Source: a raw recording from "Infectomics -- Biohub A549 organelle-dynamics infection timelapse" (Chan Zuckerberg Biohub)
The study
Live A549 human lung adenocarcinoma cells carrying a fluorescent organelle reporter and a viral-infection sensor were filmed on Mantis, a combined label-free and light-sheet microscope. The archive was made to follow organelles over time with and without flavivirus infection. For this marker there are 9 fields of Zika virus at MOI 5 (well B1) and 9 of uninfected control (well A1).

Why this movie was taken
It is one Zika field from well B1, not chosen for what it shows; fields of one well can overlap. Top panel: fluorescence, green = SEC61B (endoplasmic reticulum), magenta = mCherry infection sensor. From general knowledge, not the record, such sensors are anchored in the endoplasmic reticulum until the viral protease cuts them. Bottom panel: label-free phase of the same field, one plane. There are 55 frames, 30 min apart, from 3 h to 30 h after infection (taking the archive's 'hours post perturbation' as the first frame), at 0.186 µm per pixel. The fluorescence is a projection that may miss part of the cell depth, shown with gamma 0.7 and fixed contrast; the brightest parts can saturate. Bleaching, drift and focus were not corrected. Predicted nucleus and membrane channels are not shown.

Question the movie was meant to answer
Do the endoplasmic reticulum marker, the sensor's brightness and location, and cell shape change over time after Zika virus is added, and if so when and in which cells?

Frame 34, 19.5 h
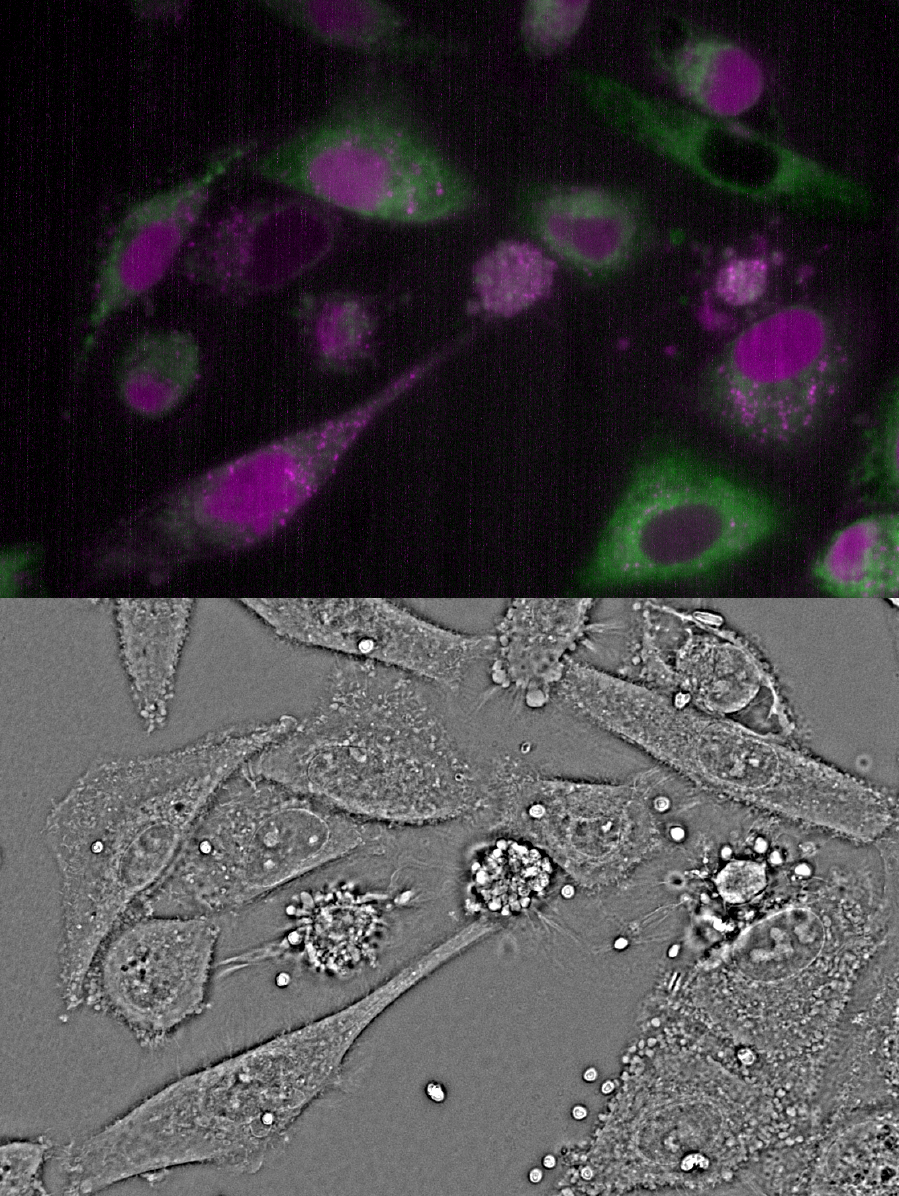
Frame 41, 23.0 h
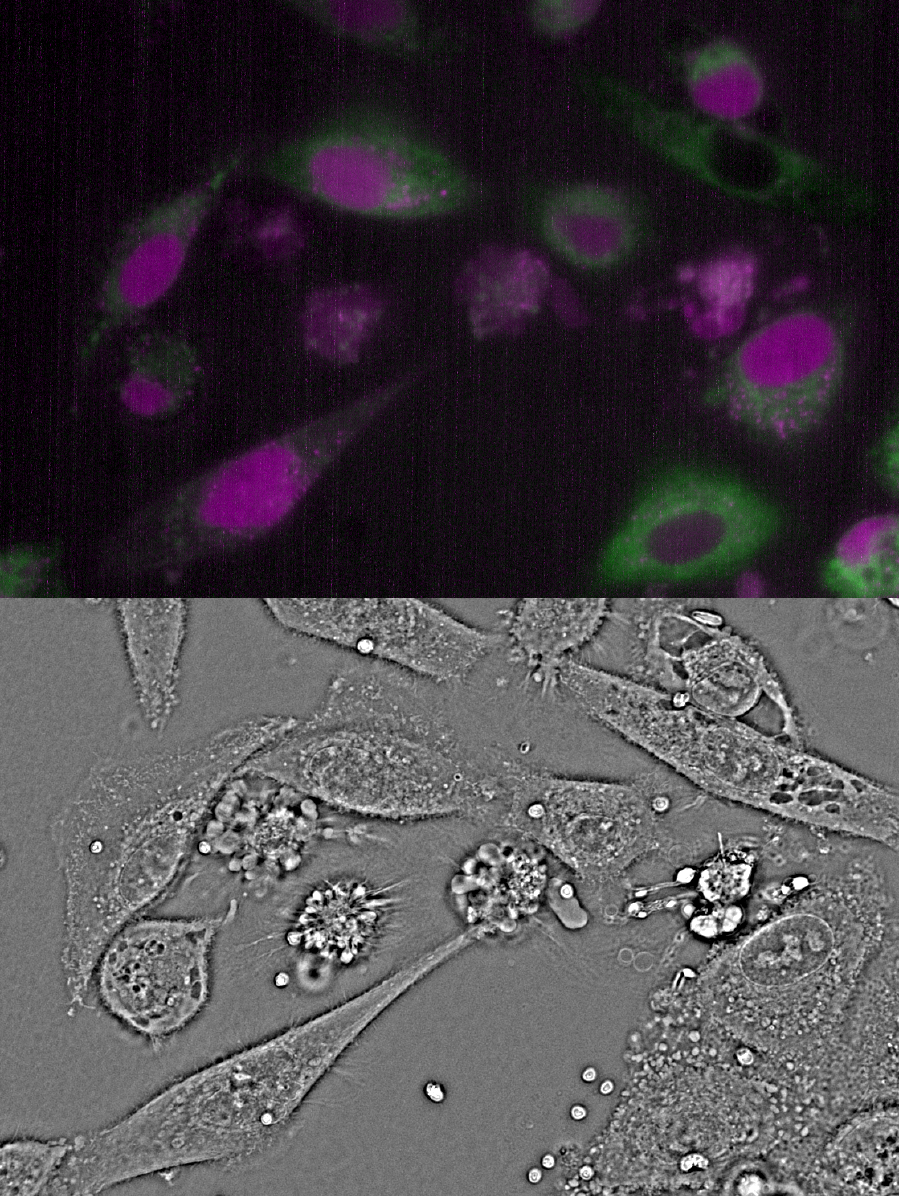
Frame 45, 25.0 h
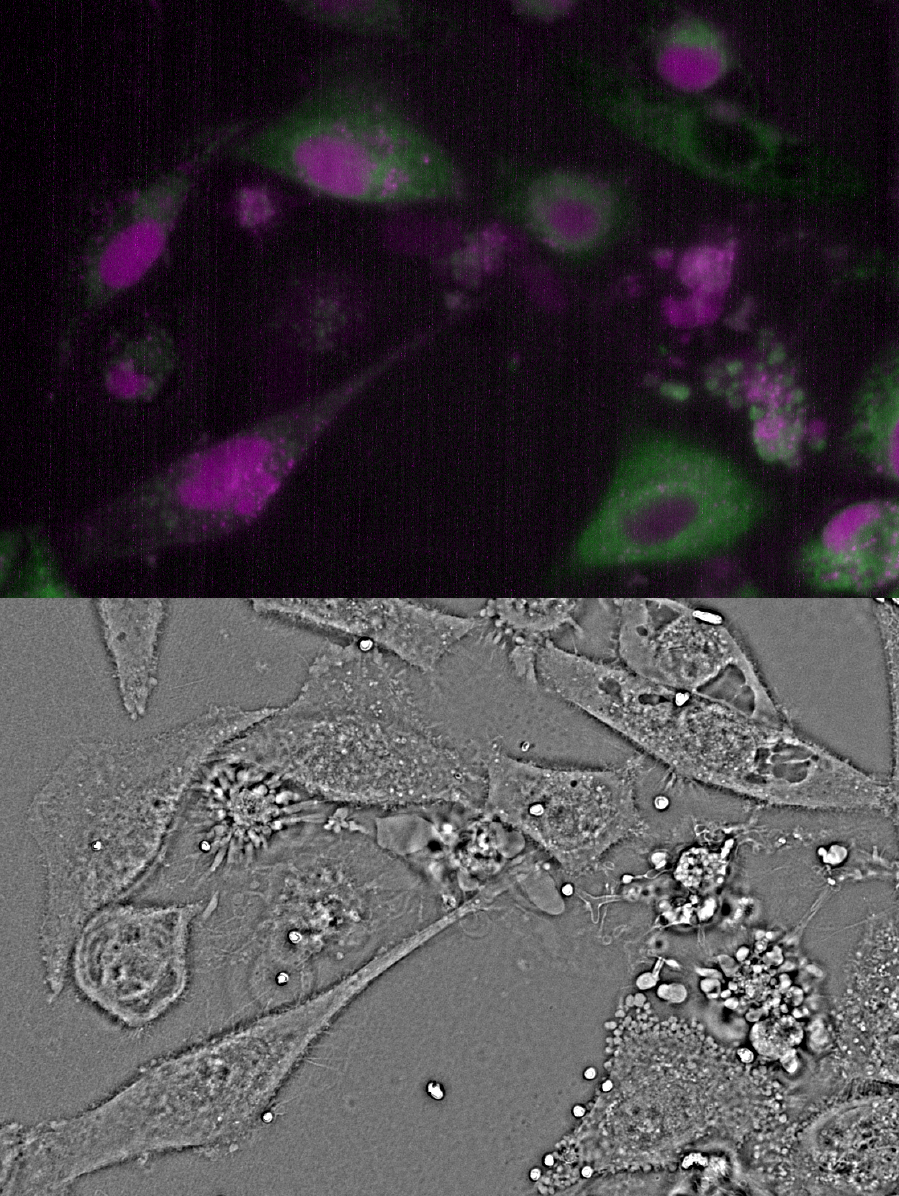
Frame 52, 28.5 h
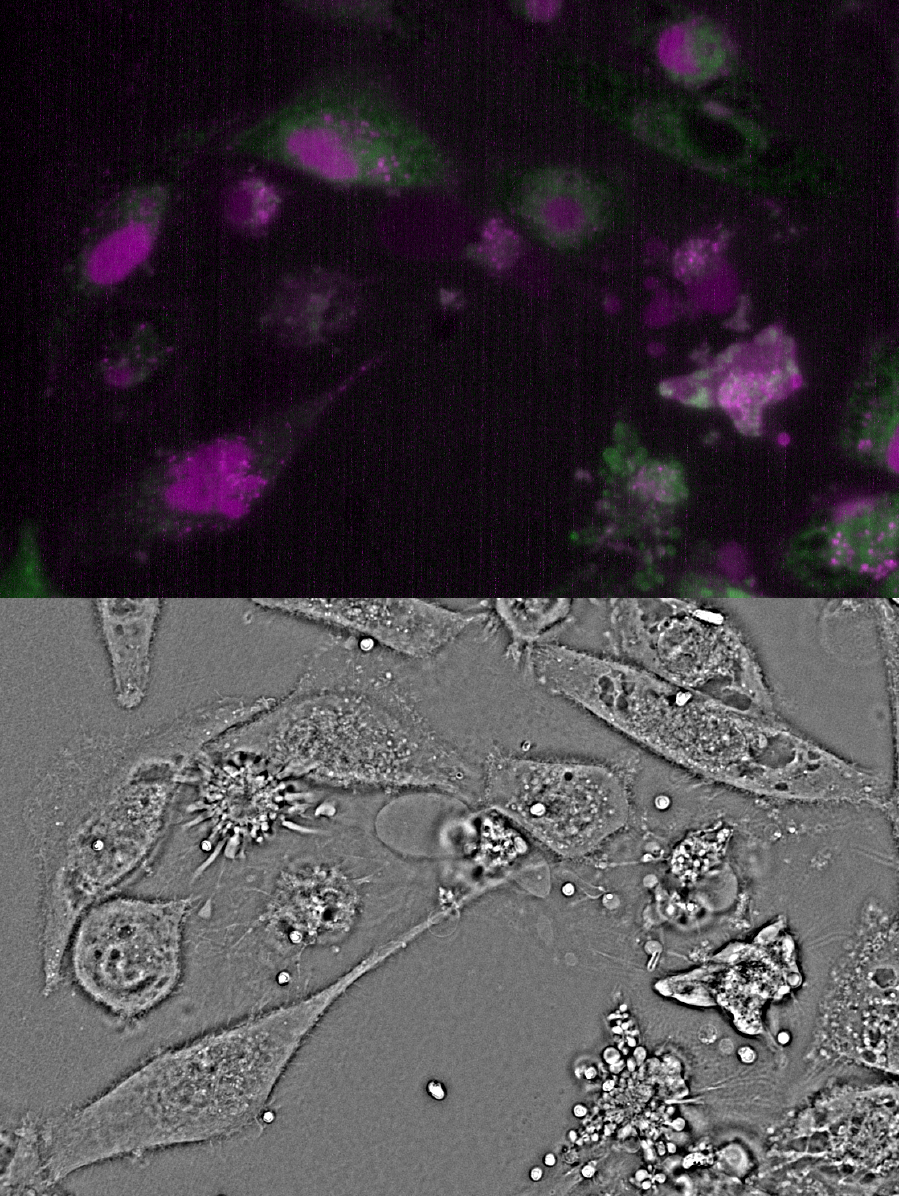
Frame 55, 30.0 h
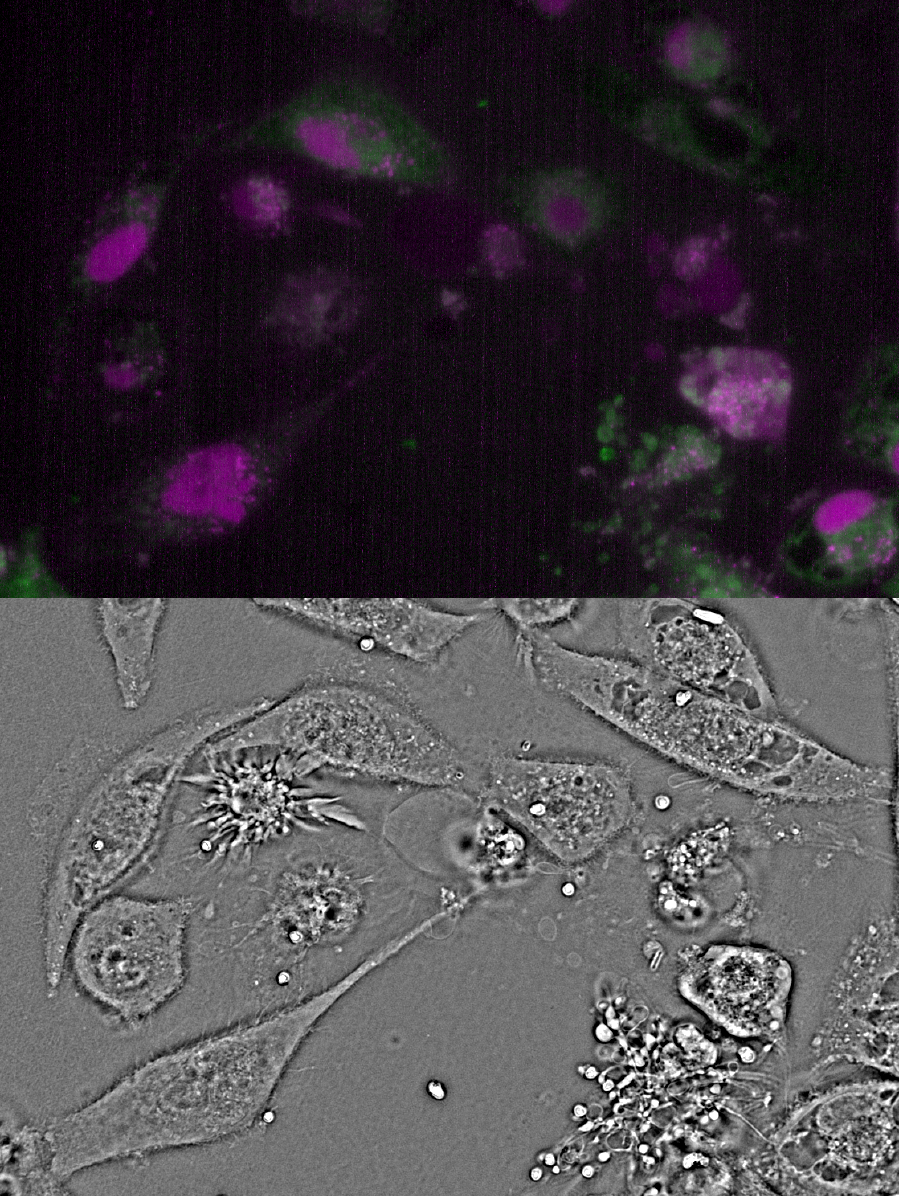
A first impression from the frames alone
Vacuolation and blebbing death look like alternative fates in this field. Frames: the cells that form or hold large clear compartments (upper-right from 17.5 h, spindle-shaped from 22 h, lower right late, lower outer-margin cell intermittently) do not become bleb clusters by 30 h. The six cells that collapse into blebs show no large compartments in the preceding frames. Established: Zika can cause ER-derived vacuolation and flaviviruses can trigger apoptosis. Inference: each cell may commit to either a vacuolating, paraptosis-like response or apoptosis, or vacuolation may reflect suppressed caspase activity. The sample is small, and the vacuolated cells may simply die later.

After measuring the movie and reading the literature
Vacuoles and blebbing death are not exclusive fates
In one Zika field none of four cells with large clear vacuoles broke into blebs, but that is expected by chance, and in another field of the same well one cell filled with vacuoles, lost them, and collapsed into blebs about five hours later.

The tests that would settle this were not run: every cell in all fields was not scored, and caspase or viral protein cannot be measured here. What can be said is narrower.

Zika virus is reported to fill some cells with large vacuoles, described as ER-derived and leading to a non-apoptotic collapse, and to kill others by apoptosis. The first reader saw vacuoles and blebbing in one field of A549 cells and asked whether each cell takes one path or the other.

The tally in that field holds. Six cells collapse into bleb clusters between frames 18 and 47, with no large clear compartments in the frames viewed beforehand. Four cells form large clear compartments and 0 of 4 has blebbed by 30 h. But vacuoles come late. Counting only the time cells spend vacuolated, no death would fall among them about 40% of the time even if vacuoles made no difference (onsets and cells at risk scored by eye). The field supports neither exclusion nor equal risk.

Another field of the same well contradicts strict exclusion with one clear cell. In 001000 a cell at the lower left opens several large clear compartments at 21.5-23.5 h, black in the SEC61 projection as well as in phase. By 24 h they are gone, the ER marker fills the arm again, and the cell stays spread for about four hours. At 28.5 h it is a bleb cluster. Agreement of the two channels makes a plane or projection effect unlikely, although elsewhere the single phase plane may hide vacuoles.

Large clear vacuoles appear by eye in 4 of 4 Zika fields and 0 of 2 control fields at the frames viewed. My automatic measure did not separate the two reliably. The Zika fields share one well and may overlap, so they are not replicates. Vacuolation also does not track the sensor simply: the vacuolated spindle cell shows no nuclear sensor above background at f28-40 and may not be infected.

Evidence against my reading: no cell was clearly seen passing straight from open vacuoles to blebs, and the counterexample closed its vacuoles first. Two vacuolated cells in 000002 survived beside a blebbing one. A temporary protective effect therefore remains possible; two ambiguous cells may argue against it. Calling these deaths apoptosis or paraptosis is inference. No paper accompanies the record. The nearest paper opened, PMC9555206, already reports vacuolation alongside apoptosis; only the single reversible episode is left as possibly new.

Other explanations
1) True alternative fates (paraptosis-like versus apoptosis): about 7%. For: 0 of 4 in the main field; in 000002 two adjacent vacuolated cells survive to f55 while a neighbour blebs. Against: 1 cell in 001000; reversibility; chance-level tally; no caspase test.
2) Open vacuoles mark a temporary lower hazard of blebbing: about 10%. For: the 5-h gap in 001000 and the survivors in 000002. Against: too few events; two ambiguous cells, a column cell in 001000 with small clear compartments at one end at f51-52 that blebs at f53, and a 000002 cell with large compartments at f39-40 beside or under an out-of-focus rounded body at f41, where overlap of two cells cannot be excluded.
3) Infection level or timing. The vacuolated spindle cell has no nuclear sensor signal above background at f28-40 (R 0-9, background 13-18; at f1 28 against 22), while most other vacuolated and blebbing cells do (fixed regions, so some later readings are off moved or dead cells). It may lack the sensor, be late, or be uninfected. One of the blebbing cells (f40) was also only weakly positive at f28 (29 against 13). Sensor state does not sort the two groups.
4) Projection, plane or display effect: phase is a single plane, so vacuoles in thick or bleb-covered cells could be missed and the 0 of 6 could be an undercount. Unlikely for the counterexample, where phase and the fluorescence projection agree.

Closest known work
Nearest opened: PMC9555206 (heparin and Zika, neural progenitors), passages read. Same: vacuolation with paraptosis-like death, and apoptosis or necrosis, in infected cultures. Differs: neural progenitors, electron microscopy and population assays; no single-cell fate test in the passages read. Left as new: only the closing of large vacuoles in a live A549 cell that later blebs, in 1 clear cell.
PMC5470047 (Monel et al. 2017, EMBO J, Zika massive cytoplasmic vacuolization and paraptosis-like death): tried, not in the open collection; known only through PMC9555206. HeLa cells, fibroblasts and astrocytes; I could not check whether it follows single cells or reports reversal.
PMC7697661 (vacuoles and TRAIL-mediated apoptosis, neural progenitors): abstract opening only. 
PMC7349056 (RIG-I and Zika-induced death in A549): abstract opening only. Same cell line; no vacuole fate in the part seen.

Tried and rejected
A dark-box statistic as an automatic vacuole detector failed: control maxima (0.32-0.36) overlap the counterexample's own value at f39 (0.36) and come near the 001000 field maximum (0.40-0.41), because cell borders also score. It is used only for one cell over time, and the comparison with controls rests on the eye. Small dark round vacuoles, present from early frames in Zika and control cells, were not counted as large clear compartments; the 001000 left-edge cell with small vacuoles that blebs at f43 was therefore not used as a counterexample. Cells outside the main field were not counted exhaustively, so no pooled hazard is given; the counterexample was found by looking for one. Green falls with time in the main field (mean 63.7 to 15.2), so SEC61 brightness was not used to classify fate. Frame 3 phase is out of focus.

